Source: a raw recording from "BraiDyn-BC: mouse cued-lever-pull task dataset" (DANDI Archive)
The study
Water-restricted, head-fixed mice learned over 15 sessions to pull a lever with the right forelimb within 1 s of a tone and hold it for water. Wide-field calcium imaging was combined with behavioural measurements to relate cortex-wide activity to movement and learning.

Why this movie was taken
It is one session of many, not chosen for its content: training day 10, awake female VGluT1-Cre::Ai162 mouse VG1-GC#109, 130 days old. GCaMP6s in excitatory neurons reports population calcium, not single cells, through intact skull. Olfactory bulbs are at top, visual cortex at bottom, left hemisphere on the left. Left panel: blue-excited fluorescence, fixed contrast. Right panel: blue minus violet dF/F against each pixel's 25th percentile in the clip, -6.5% (black) to +24.7% (white); some blood-flow signal remains on vessels. Each frame averages 9 raw frames (about 0.3 s), blurring faster events; 0 to 59.4 s. Scale not recorded. Tones (0.2 s), each followed by a successful pull: 3.9, 19.1, 35.2, 48.2 s; water: 4.1, 19.4, 35.5, 48.4 s. Other pulling bouts: 0.1-0.5, 8.3, 10.6-15.3, 24.6-26.0, 29.3-31.9, 40.7-41.3, 43.3-44.2, 53.6-54.9, 56.0-58.0 s. The lick sensor failed, so licking is unknown.

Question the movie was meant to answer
Does activity across dorsal cortex change around tones, lever pulls, water or other movement, and if so where and when?

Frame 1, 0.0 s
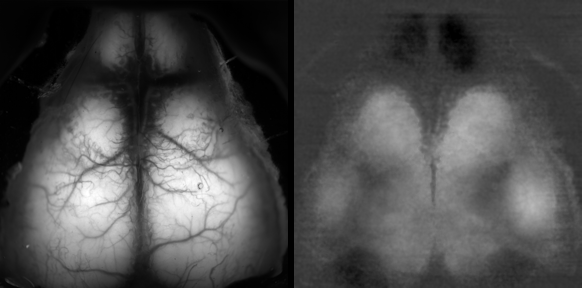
The dorsal cortex of an awake mouse is seen through intact skull: olfactory bulbs in front, then frontal motor areas, somatosensory cortex and, at the back, visual cortex, with surface vessels and the midline sinus absorbing light over them. Excitatory neurons carry GCaMP6s, so spiking lets calcium in and raises fluorescence. Each point pools many cell bodies and their processes, and the sensor's slow decay outlasts the spikes. In other work, motor and somatosensory areas act together during limb movement, and licking and whisking also engage wide areas. This session asks how tone, pull and water change that pattern in a trained animal.

The cortex is already active in a regional pattern, well before the first tone at 3.9 s. Both frontal motor regions are raised, along with a lateral patch on each side, probably lateral somatosensory cortex, while the cortex just medial to each patch, the posterolateral cortex and the olfactory bulbs are lower. A pull begins within this frame's averaging window, so movement may contribute, but activity from before the clip could also persist. The right lateral patch is stronger than the left, which right-forelimb input, crossing mainly to the left hemisphere, does not readily explain; whisker or face movement is possible.

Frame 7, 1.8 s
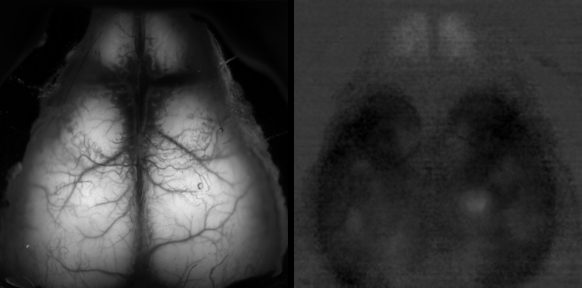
Excitatory activity spreads across both hemispheres around the end of the first pull, then collapses within about a second. Frontal motor and lateral areas rise together at 0.3 s. Frontal cortex begins to ease at 0.6 s and is near its reference by 1.2 s, while a bilateral band from lateral somatosensory cortex to a medial parietal patch, probably hindlimb or trunk cortex, stays high through 0.9 s. This fits motor drive followed by sensory feedback from forelimb, face and body, although wholly shared arousal is also possible. Its near symmetry argues for whole-body engagement rather than right-forelimb input alone.

By 1.8 s most of the cortex lies below its reference level, frontal and lateral areas most, with one right parietal focus lingering. GCaMP6s decays slowly, so spiking must have dropped sharply; a delayed blood-volume rise, incompletely removed by violet subtraction, could deepen the dip. The olfactory bulbs instead rise from about 0.9 s and stay modestly raised, perhaps reflecting altered breathing or sniffing. No tone has sounded, so none of this is cue-evoked.

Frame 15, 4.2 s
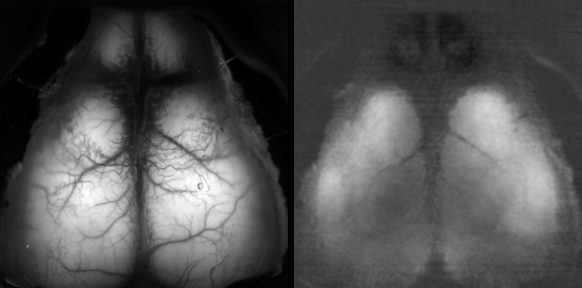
Frontal motor cortex becomes active before the tone, and the tone-pull-water sequence then arrives on top of that rise. The post-movement dip largely lifts by 2.1 s, and the right parietal focus fades by 2.7 s. Both frontal areas climb from 3.0 s, joined at 3.3 s by a band reaching lateral somatosensory cortex. With no lever pull recorded then, this probably reflects preparation, anticipation or unmeasured face, whisker or licking movement.

At 3.9 s, around tone onset, frontal cortex is strong while medial parietal cortex is bilaterally low, so this is not yet uniform arousal. By 4.2 s lateral cortex has brightened sharply, the parietal dips have lifted and medial posterior cortex rises. That second step fits pull execution, sensory feedback and mouth movements at the water, but tone, pull and water fall within about 0.3 s and cannot be separated. The olfactory bulbs fall from 3.0 s, again opposite to frontal cortex; breathing or blood-volume changes could contribute.

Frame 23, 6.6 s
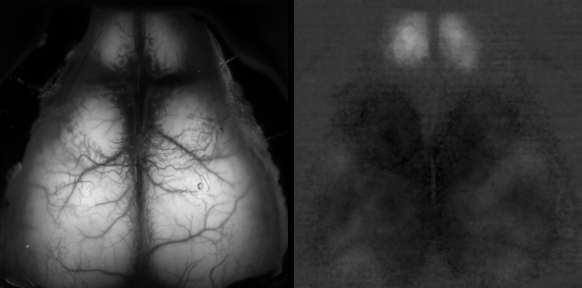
Cortical activity after water moves from frontal motor areas into posterior sensory areas, then shuts down once pulling ends. At 4.5 s the excitation covers both hemispheres, including medial posterior cortex, while medial frontal cortex is already fading. By 5.1 s medial frontal cortex is low. A lateral band, probably including mouth and face cortex, stays active, and paired parietal foci emerge, probably hindlimb or trunk cortex, around lower lateral patches that may be whisker cortex. The foci last through 5.7 s, matching the lever pulling that continues to 5.5 s and above-average body movement on the load sensor. Pulling and the postural effort around it are therefore the simplest drivers; drinking could add to them, and lingering GCaMP6s fluorescence may extend them slightly.

Between 5.7 and 6.3 s activity collapses, and by 6.6 s most of the cortex is below reference, frontal areas deepest. This repeats the sequence after the first, uncued pull, so it does not require the tone or reward. The olfactory bulbs rise by 5.1 s and stay high as cortex falls, which argues against one global brightness change; sniffing or local blood flow could explain it.

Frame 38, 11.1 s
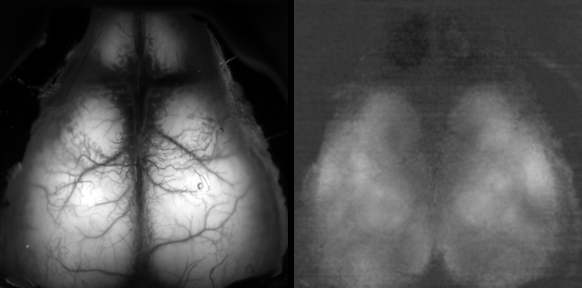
Excitatory activity across the dorsal cortex stays low after the rewarded trial, rises briefly around a short pull, then spreads widely during a longer pulling bout. No tone or water occurs here, so neither is needed for this change. Around the 8.3 s pull, from 7.8 s, the frontal motor areas and paired lateral patches, probably face or lateral somatosensory cortex, rise modestly, and parietal cortex joins weakly only at 8.4 s. By 9.0 s that rise is gone.

At 10.2 s, shortly before the next bout, parietal and medial somatosensory cortex fall to a deep bilateral low, with medial frontal cortex slightly higher. A similar parietal low preceded the broad activation at 4.2 s. The load sensor reads far below average from 6 to 10 s, so the low probably marks quiet posture with little bodily feedback, though blood volume could contribute. By 11.1 s, with pulling under way, lateral somatosensory and parietal cortex are strongest and medial frontal cortex weaker, consistent with sensory feedback plus arousal; near symmetry again suggests whole-body engagement. The olfactory bulbs stay near reference as cortex rises.

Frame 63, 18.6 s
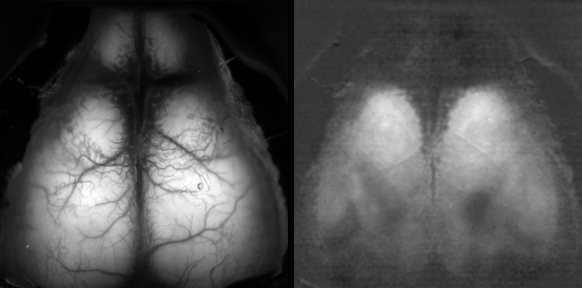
Excitatory activity settles into a sustained posterior pattern during the long pulling bout, then switches to a frontal-lateral one after it ends. From 12.3 to 15.0 s the paired parietal foci, probably hindlimb or trunk cortex, stay high while frontal motor cortex and probable whisker cortex stay low, apart from a brief frontal and lateral flicker at 14.7 s. Holding this for nearly 3 s requires continued input, beyond slow GCaMP6s decay. The load sensor reads two to two and a half times its session average here, so whole-body movement or postural effort probably supplies that input, with lever pulling not demanding high frontal population activity throughout. The midline sinus also brightens, so blood-flow signal or brain movement contributes there.

By 16.2 s, after pulling stops, the foci have collapsed and lateral cortex is lowest. At 17.4 s frontal and lateral patches are strongly active while the body is nearly still and no pull is recorded; licking, face movement or anticipation is possible. After a partial ebb, frontal activity is high again at 18.6 s and reaches backward along the midline, with small parietal lows remaining, resembling the state before the first tone. The olfactory bulbs brighten about a second into the bout, stay high with the parietal foci and fall as frontal cortex rises.

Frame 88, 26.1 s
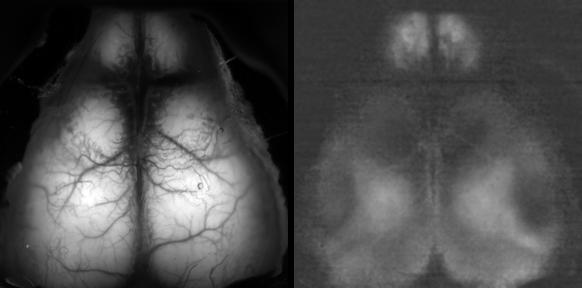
The rewarded trial runs the same frontal-to-posterior sequence as the first, and its posterior phase lasts longer because pulling does. By 19.8 s, just after tone, pull onset and water, excitation covers both hemispheres and fills the parietal lows, while medial frontal cortex is already easing. A right lateral patch, probably face or mouth cortex, is strongest, again not what right-forelimb input alone would predict. At 21.0-22.2 s medial frontal cortex is low, while the paired parietal foci and an adjoining right somatosensory spot stay high. The mouse keeps pulling from 19.3 to 22.0 s, so pulling with postural adjustment or left-paw use can sustain them, with drinking as a possible addition. Fading begins as the pulling ends, and by 23.7 s cortical activity has collapsed.

The uncued bout at 24.6-26.0 s drives a weaker version: broad, laterally weighted activity at 24.9 s, then parietal foci over low frontal cortex at 26.1 s. Tone and water are therefore unnecessary for the pattern, though they may accompany more vigorous behaviour. The olfactory bulbs rise with each posterior phase but outlast the foci, still raised at 23.7 s, so their signal is not simply tied to them.

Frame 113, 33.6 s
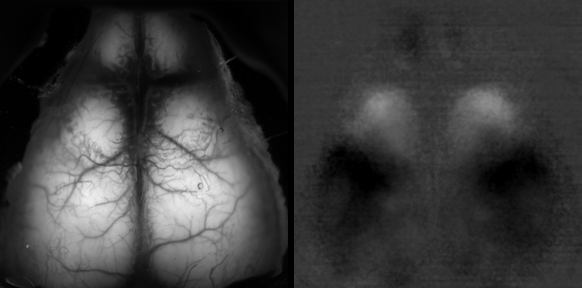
The excitatory network runs another full cycle without tone or water: frontal motor cortex is active first, the whole cortex joins as pulling starts, and parietal cortex dominates late in the bout before activity collapses. Frontal areas are already raised at 27.3 s and peak around 28.2 s, with the left probable whisker cortex still active at 28.5 s, but they ebb by 28.8 s and only recover as the pull at 29.3 s begins. The frontal rise is therefore not a simple ramp into the pull; preparation, whisking or licking could drive it.

At 30.0 s, during the bout, a small left somatosensory spot is especially bright. Its side fits right-forelimb feedback, although the surrounding activity remains bilateral. By 31.2 s frontal cortex is low and the parietal foci high, with the olfactory bulbs and vessel-contaminated midline also raised; by 32.4 s, just after pulling ends, cortex has fallen to or slightly below reference.

At 33.6 s frontal cortex is active again while lateral somatosensory cortex is deeply low on both sides, 1.6 s before the next tone. Body movement is well below average then, so reduced sensory drive is likely, with local inhibition or delayed blood-volume change possible too. The frontal rise recurs between bouts, so it is not specific to cued trials.

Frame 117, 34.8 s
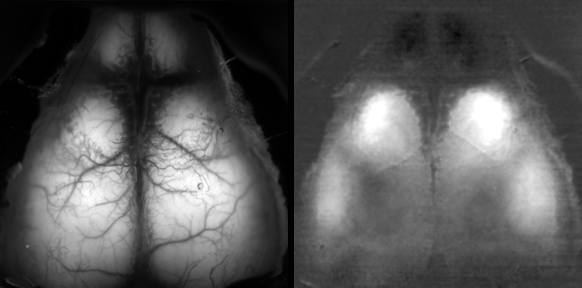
The frontal motor areas build to their strongest activity of this interval before the tone at 35.2 s, so the cue cannot have caused it. The rise comes in two steps. By 33.9 s both frontal areas have surged and the lateral somatosensory low has lifted; after a partial ebb at 34.2 s, frontal activity climbs again through 34.8 s. Probable face or whisker cortex joins on both sides, more strongly on the right, while more medial parietal cortex lags and the olfactory bulbs stay low.

Excitatory neurons are probably firing in repeated bursts, because GCaMP6s would smooth out anything brief. With no pull recorded, licking, whisking or preparation could drive them; anticipation is possible, but similar rises occurred away from tones. The earlier low lifted within about 0.3 s, which makes slow blood-volume change a less likely main cause than reduced spiking. The sharp rear edges of the frontal areas follow large vessels, so they are not necessarily area borders.

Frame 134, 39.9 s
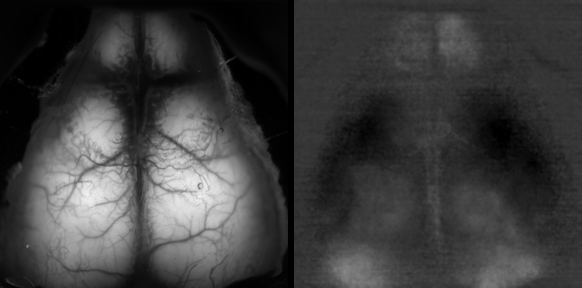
The third rewarded trial repeats the frontal-to-posterior sequence. By 35.7 s, just after tone, pull onset and water, excitation covers both hemispheres as the frontal surge wanes, and the right lateral cortex, probably face or mouth, is strongest. Parietal foci dominate by 36.6 s with the same right somatosensory spot as in the second trial; left-paw use or posture could explain its return. That spot fades by 38.1 s, but the foci outlast it to about 39.3 s, while probable whisker cortex is low around 38.1 s. Lever pulling continues to 38.9 s with above-average body movement, so the long posterior phase tracks the pulling; drinking may contribute early on.

By 39.9 s, 1 s after pulling ends, activity has collapsed, deepest in frontal and anterolateral cortex, but paired posterior lateral patches, probably visual cortex, stay raised. Visual input or lingering arousal is possible. The midline sinus and nearby vessels brighten by 38.1-39.0 s, so delayed blood-flow change probably contributes to the late pattern. The olfactory bulbs rise by 37.2 s and fade with the foci, unlike the second trial.

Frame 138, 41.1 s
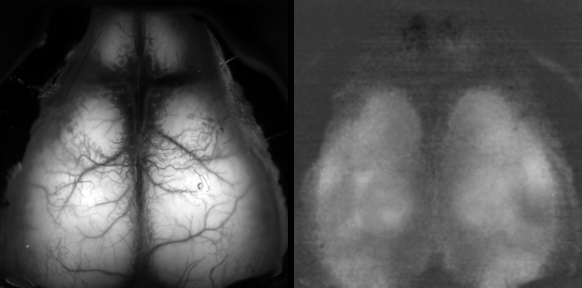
Excitatory activity swings from its deep trough to cortex-wide activation in about 0.6 s around the short uncued pull (40.7-41.3 s). Frontal and anterolateral cortex falls further at 40.2 s, while the probable visual patches stay raised. By 40.5 s both frontal motor areas have surged, with somatosensory cortex still low, and by 40.8 s the rest of both hemispheres has joined. This fits motor drive followed by sensory feedback and arousal, though the averaging window may include pull onset. The abrupt reversal suggests that reduced spiking, more than slow blood-volume change, made the trough. The frontal lead is also brief here, so a seconds-long build-up is not needed before a pull.

At 41.1 s medial frontal cortex eases as lateral cortex brightens, most on the right, probably face or mouth. Small left somatosensory and parietal foci stand out; the former resembles the spot at 30.0 s and could carry right-forelimb feedback. The olfactory bulbs drop as frontal cortex rises, as before.

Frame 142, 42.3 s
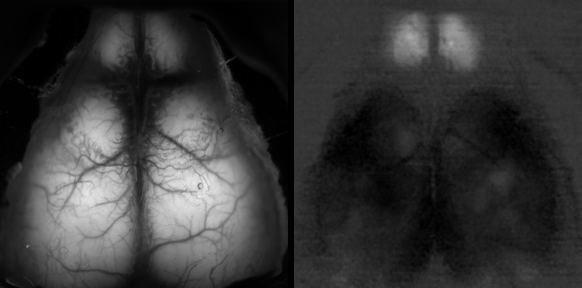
Cortical excitation passes from motor to sensory areas as the short uncued pull ends, then shuts down within about a second. By 41.4 s medial frontal cortex has dropped while lateral somatosensory and parietal cortex stay high. Small somatosensory spots stand out on both sides; the left fades first, by 42.0 s, and the right outlasts it, faintly visible at 42.3 s. The right spot accompanied pulling after water in earlier trials, so its return here shows that drinking is not required; left-paw or postural feedback is more plausible.

By 42.3 s nearly all dorsal cortex is below reference, frontolateral areas deepest. The posterior phase is much shorter than after the third reward, but so is the pulling, about 0.6 s against 3.5 s, so a separate prolonging effect of reward is not needed. Darkening vessels suggest that blood flow deepens the trough.

The olfactory bulbs climb from slightly low to clearly raised over roughly a second after pull onset, reaching their high by 42.0 s, when cortex is already falling. A lagging change in sniffing would fit, as would a delayed local blood-flow response; breathing was not measured.

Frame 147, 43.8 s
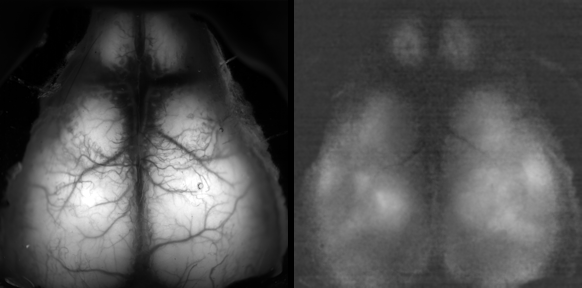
Excitatory activity recovers in two steps around the next uncued pull (43.2-44.2 s): a frontal-lateral burst first, then cortex-wide engagement. At 42.6 s the trough is deepest in parietal and medial posterior cortex, with anterolateral cortex also low, while medial frontal cortex is already lifting. By 42.9 s both frontal motor areas and a compact lateral patch on each side, probably face or whisker cortex, have surged while parietal cortex remains low. Preparation or a brief face or whisker movement could drive this; its partial ebb at 43.2 s argues against a simple ramp into the pull.

With pulling under way, at 43.5 s, activity fills both hemispheres, fitting sensory feedback plus arousal. By 43.8 s left medial frontal cortex eases while the left parietal focus and a small somatosensory spot lateral to it sharpen, consistent with feedback from the right side of the body. The right hemisphere is at least as active but more diffusely, so wider body movement is likely too. The olfactory bulbs decline steadily from 42.3 to 43.2 s, starting before the frontal burst, so that burst does not trigger their fall.

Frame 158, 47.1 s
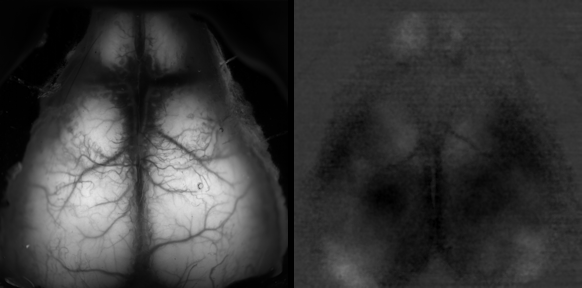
Excitatory activity completes the posterior phase of the uncued bout, then runs a smaller frontal-to-posterior cycle with no lever pull recorded. At 44.4 s, just after pulling ends, the parietal foci and bands curving behind probable whisker cortex are strong while medial frontal cortex is low. By 45.0 s most of this has collapsed, with parietal and posterolateral remnants.

At 45.6 s a compact anterolateral frontal patch rises on each side over otherwise low cortex, and by 45.9 s modest activity fills both hemispheres. Because the lever is not being pulled, licking, face movement or an arousal fluctuation is likelier. By 46.5 s medial frontal cortex has eased, leaving lateral and posterolateral cortex raised.

By 47.1 s, 1.1 s before the tone, parietal and anterolateral cortex are deeply low, the left parietal focus most. Posterolateral patches persist, probably lateral visual cortex, though auditory or temporal cortex is possible. The olfactory bulbs show only a small peak at 46.5 s, after the frontal one, so they trail cortex here rather than simply opposing it.

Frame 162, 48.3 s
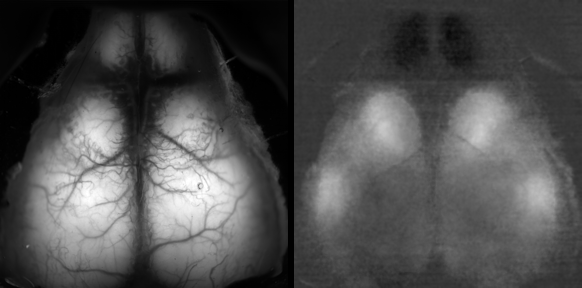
The frontal motor areas lead again in the fourth rewarded trial, with widespread activation joining around the tone, pull and water. Excitatory activity first falls further: at 47.4-47.7 s the paired parietal lows deepen and the probable visual patches fade. Frontal cortex is already rising modestly on both sides at 47.7 s, before the 48.2 s tone, so the cue did not start it; preparation, licking or face movement could. The rise is weaker than the surge before the third tone, so a successful pull does not need such strong frontal activity beforehand.

The parietal lows begin lifting by 48.0 s. By 48.3 s frontal cortex surges and a compact lateral patch on each side, probably face or whisker cortex, joins it, while parietal cortex rises only moderately. This fits movement drive with facial sensory input, but frame averaging cannot separate tone, pull and water. The olfactory bulbs drop by 47.4 s, before the clear frontal rise, so a breathing or sniffing change may precede it.

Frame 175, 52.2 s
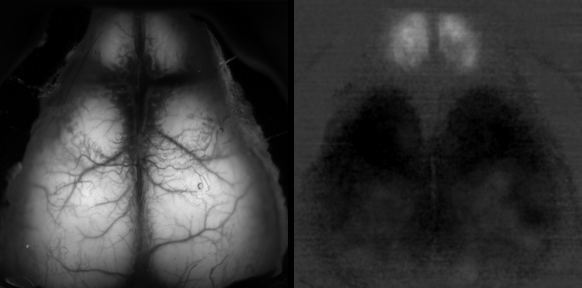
Cortical activity in the fourth rewarded trial moves from frontal to sensory areas, holds there for over 2 s while pulling continues, then collapses. By 48.9 s, about 0.5 s after water, medial frontal cortex is low while both parietal foci light up around small bright cores. The right somatosensory spot, just anterolateral to its focus, rises with them and peaks at 49.5 s, with a weaker left counterpart, whereas the right focus is highest near 50.7-51.0 s. The spot and foci begin together to within one frame, so inputs from different body parts, perhaps forepaw and hindlimb or trunk, may differ in duration, but no order of arrival can be read.

Through 50.4-51.0 s the foci and bands curving around low probable whisker cortex stay strong. The mouse pulls until 51.0 s, so pulling and postural effort can sustain them, with drinking possible as well. They fade within a second of the last pull, and by 52.2 s nearly all cortex is below reference, frontolateral areas deepest, while the olfactory bulbs stay high, as in the second trial. Vessels and the midline sinus brighten most sharply around 48.9 s; so brief a change could reflect brain movement as well as blood flow.

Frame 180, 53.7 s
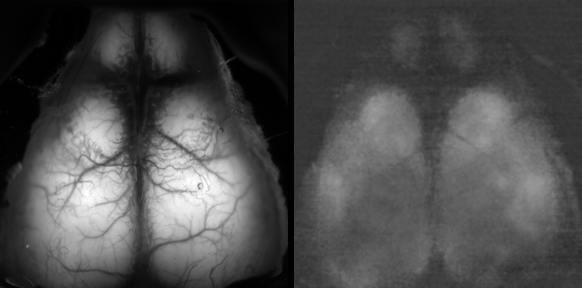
Excitatory activity climbs out of the post-reward trough in uneven steps, then engages both hemispheres as the uncued bout begins at 53.6 s. At 52.5 s both frontal motor areas rise modestly, along with strips flanking the midline behind them, probably retrosplenial cortex. This partly fades by 52.8 s, and by 53.1 s the paired parietal lows have deepened, so recovery is not a steady return to baseline. The load sensor is nearly silent from 52 to 54 s, so these early steps need no large body movement.

By 53.4 s the posteromedial part of frontal cortex, probably secondary motor cortex, is raised, more clearly on the left, while lateral somatosensory cortex stays low. This could be preparation for the right-forelimb pull, though averaging may include its onset. At 53.7 s frontal cortex and lateral face or whisker cortex are strongest, while parietal cortex joins more moderately, fitting movement drive with sensory feedback and arousal.

The olfactory bulbs fade to reference by 53.4 s and barely change with the cortical surge. In earlier bouts their rise also came well after pulling began, so a delayed sniffing or blood-flow response would fit.

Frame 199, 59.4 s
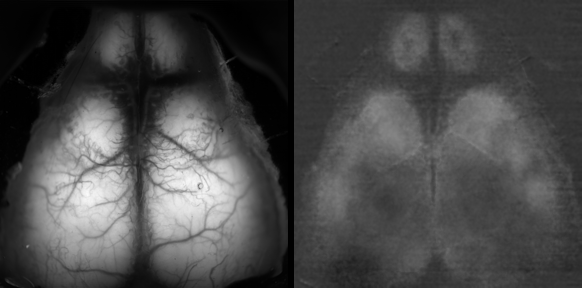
Excitatory activity runs through two uncued bouts with only a partial shutdown between them, then collapses and restarts frontally. By 54.6 s medial frontal cortex has dropped while lateral somatosensory bands, parietal foci and small somatosensory spots on both sides are strong. After pulling stops, at 55.5 s, the foci persist while frontal and lateral cortex fall to or below reference, and the midline sinus brightens, so blood flow or brain movement contributes there.

During the next bout, at 56.4 s, lateral cortex is active again but medial frontal cortex remains low, rising only slightly at 56.7 s. Pulling therefore continues without high medial frontal population activity, though a brief surge at onset could be missed. From 56.7 s activity extends into posterior, probably visual, cortex, fitting arousal or visual input, and the olfactory bulbs peak later, at 57.6 s, perhaps with sniffing.

By 58.5 s activity has fallen to about reference, and by 58.8-59.1 s most of the cortex is below it. At 59.4 s frontal and lateral patches are active again with no pull recorded, while the bulbs are still fading. Across the clip, the parietal foci follow pulling and body movement, frontal cortex also rises between bouts, and no tone response can be separated.

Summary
Excitatory neurons across the dorsal cortex work in a recurring, nearly symmetrical sequence. Frontal motor areas and lateral patches, probably face or whisker cortex, rise first. Both hemispheres then join, lateral somatosensory cortex and paired parietal foci outlast medial frontal cortex, and activity collapses. This plausibly reflects motor drive, then bodily feedback and arousal.

The sequence surrounds all four rewarded pulls (3.9, 19.1, 35.2, 48.2 s), after which the mouse kept pulling to 5.5, 22.0, 38.9 and 51.0 s. It also appears in whole or part around uncued bouts, including 24.6-26.0, 29.3-31.9 and 40.7-44.2 s. The parietal foci last as long as the pulling and fade about 1 s or less after it stops, except between the closely spaced last two bouts. They are held longest in the unrewarded bout (12.3-15.0 s), when body movement was greatest and frontal cortex low. Across the clip their activity tracks the load sensor (r about 0.87), as it does in two other sessions of this mouse (0.86, 0.91). Troughs follow movement at 1.8, 6.6, 39.9, 42.3 and 52.2 s. Frontal activity also rises with no pull recorded, as at 17.4, 28.2 and 59.4 s. GCaMP6s decay and residual blood-flow signal shape the timing and the late vessel-like patterns.

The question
Partly. Cortex-wide activity clearly changes around pulls: frontal and lateral first, widespread by 4.2, 19.8, 35.7 and 48.9 s, then parietal-somatosensory while pulling lasts, before collapse. Similar activity in uncued bouts (11.1, 30.0, 40.8-41.4, 43.5 s) shows that neither tone nor water is required. The long posterior phases after some rewards match long pulling, so they are no evidence for a reward signal.

No separate tone or water response can be isolated here: tone, pull onset and water fall within about 0.3 s, roughly one averaged frame, and frontal cortex was already rising before tones (3.0-3.6, 33.6-34.8, 47.7 s). In a day-13 session of this mouse, two tones came 0.9 s before the pull, and broad activity rose in the next frame, before the pull registered. A tone-linked component may therefore be hidden here, though unrecorded early movement could also explain that rise. One session cannot address learning, and licking is unknown.

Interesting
1. Parietal cortex is low while frontal cortex is raised before several broad activations (3.6, 17.7, 33.9, 47.7 s), with body movement well below average. This could mark preparation or quiet posture with reduced sensory drive. In a self-initiated lever task, mice also moved less before pulls, and cortical signals changed seconds ahead [PMC9671502]. The pattern is clear, its meaning uncertain. Body and face video, with inhibitory-neuron imaging or brief frontal silencing, could test it.

2. The olfactory bulbs often oppose frontal cortex, but mainly because they trail pulling by about 1.2 s, against 0.3-0.6 s for parietal-somatosensory cortex. Sniff bursts raise bulb output-cell calcium in other awake head-fixed mice even in clean air [PMC3610170], so movement followed by faster sniffing could produce this; delayed blood flow could too. Confidence is moderate for the lag, low for the cause. Nasal airflow recording with improved haemodynamic correction would help.

3. A right somatosensory spot becomes clearly brighter than its left counterpart late in three rewarded bouts (21.0-22.2, 36.6-37.5, 50.1-51.0 s) and briefly outlasts it without water (42.0-42.3 s). Because right-paw input crosses mainly to the left, left-paw or postural feedback is plausible. In other sessions of this mouse the stronger side varies between bouts and can be the right without reward. The asymmetry is fairly certain, its source is not. Sensory mapping, paw tracking and left-paw nerve block could identify it.

